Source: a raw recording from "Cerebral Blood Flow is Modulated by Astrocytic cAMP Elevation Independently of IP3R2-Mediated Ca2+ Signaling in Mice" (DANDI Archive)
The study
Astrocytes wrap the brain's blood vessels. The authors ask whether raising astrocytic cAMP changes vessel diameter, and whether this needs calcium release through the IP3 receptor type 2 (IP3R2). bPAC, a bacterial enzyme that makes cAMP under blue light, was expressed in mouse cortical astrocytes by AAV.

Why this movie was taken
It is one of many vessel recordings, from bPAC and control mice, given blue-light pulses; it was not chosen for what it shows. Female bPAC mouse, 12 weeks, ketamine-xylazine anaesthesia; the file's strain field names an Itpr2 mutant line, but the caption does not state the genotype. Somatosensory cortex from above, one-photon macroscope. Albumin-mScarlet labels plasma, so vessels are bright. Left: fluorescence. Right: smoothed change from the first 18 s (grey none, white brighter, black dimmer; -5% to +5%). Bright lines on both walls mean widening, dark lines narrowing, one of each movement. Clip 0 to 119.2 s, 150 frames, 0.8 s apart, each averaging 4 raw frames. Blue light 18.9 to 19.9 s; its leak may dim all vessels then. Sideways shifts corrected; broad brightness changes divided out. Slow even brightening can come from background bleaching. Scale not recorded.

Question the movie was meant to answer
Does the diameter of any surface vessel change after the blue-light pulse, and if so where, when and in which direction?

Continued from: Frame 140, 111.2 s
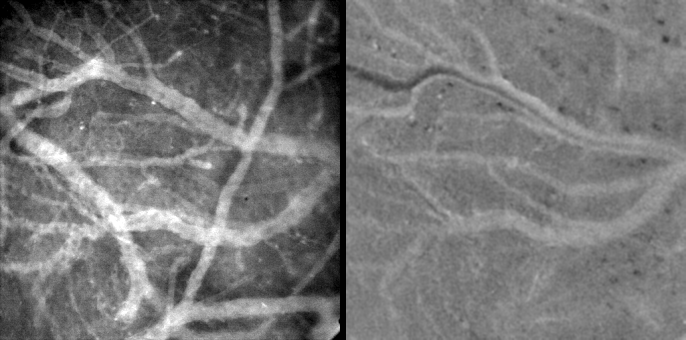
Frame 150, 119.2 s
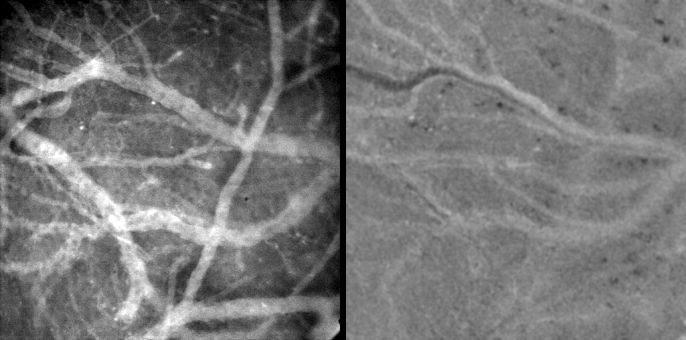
The artery ends the recording near its resting tone, about 99 s after the light. Its lower course and the joined vessel gain short, mostly one-sided lines at 113.6 s and again at 116.8 to 117.6 s, but these are gone at 115.2 and 119.2 s. They accompany width changes of about 2%, as at rest, so they probably reflect small pressure or tone fluctuations. A dark line beside a bright one follows only one edge of the long diagonal vessel, fitting a small shift better than constriction.

The drainage network still fills and clears, less strongly than at 111.2 s. The upper vein's dim core persists while the lower tributary's stream comes and goes, so unlike blood probably still runs side by side there.

Overall, the clear response is one dilation of the artery and its branches, starting 3 to 4 s after the light ended, peaking at 10 s, held partly with dips and over by 32 s. The diagonal, probably venous vessel widened later and less. The arterial response fits cAMP-driven relaxation, but without a control or known genotype this movie cannot establish the cause or IP3R2's role.

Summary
Smooth muscle sets the width of pial arteries, and in other work astrocytes signal to it through their endfeet; thin-walled veins mostly follow flow and pressure. Before the light, the probable artery wavered by only about 2% while bright and dim blood moved through the drainage network in laminar streams. During the pulse (18.9 to 19.9 s), all vessels dimmed together and then recovered, probably because of leaked light.

From 23.2 to 24.0 s the artery and the vessel joined to it widened along their whole lengths, reaching 7 to 11% at 29 to 31 s, probably as smooth muscle relaxed; small branches widened too. All stretches fell almost to resting width at 32.8 s, rewidened to about two thirds of the peak with further dips, and returned to rest between 50.4 and 52.0 s. The long diagonal vessel, probably a vein, widened slowly to about 2.5% at 42 to 52 s and recovered by about 80 s. Later arterial widenings of 2 to 4% were brief. Other veins kept filling and clearing without clear widening, and a dim core persisted in the upper vein.

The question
Yes: after the pulse, the artery, the vessel joined to its lower end and their small branches dilated. Widening emerged 3 to 4 s after the light ended, peaked at about 10 s and was over by about 32 s. The best evidence is the paired lines at 24.0 to 30.4 s; 36.8 s shows the sustained part, 20.0 s no clear widening yet, and 119.2 s no remaining pair. The diagonal vessel shows a smaller, delayed widening. I saw no convincing constriction below rest.

Percentages are apparent widths, and there is only one pulse. The movie does not show the cause: it has no control, cAMP or calcium signal, and the genotype is unstated, so IP3R2's role stays open. Blue light alone can dilate surface arterioles in mice without light-sensitive proteins (PMC5290324). In one control recording of this dataset the main vessel rose by about 2% around the pulse and later drifted, with no comparable transient dilation; another recording from this mouse widened by only about 2%. One control of uncertain vessel type cannot settle the matter.

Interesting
1. The diagonal vessel widens more than 10 s later than the artery and ignores its dips. A vein distending passively with flow or pressure is my guess, and its identity is inferred. Red-cell velocity and diameter in both vessels over repeated pulses would test it.

2. The dilation is broken by shared dips at 32.8 and 40.8 s, and brief 2 to 4% widenings recur around 68, 89, 100 and 106 s. All arterial stretches change together while vein width and focus do not follow, so these are real arterial changes, but tone and blood pressure cannot be separated. I found no reliable order of spread along the artery. Faster imaging with blood pressure and no-light recordings would help.

3. Bright blood pulses reach the downstream lower vein about 0.8 s after the thin tributaries, roughly every 3 s early and nearer 4 s later, while a dim core follows one tributary of the upper vein. The streams are convincing; breathing, an undersampled heartbeat and higher red-cell content are guesses. The dimming of that tributary began before the light, so it is probably not a response. Line scans of labelled red cells with respiration and ECG would test this.

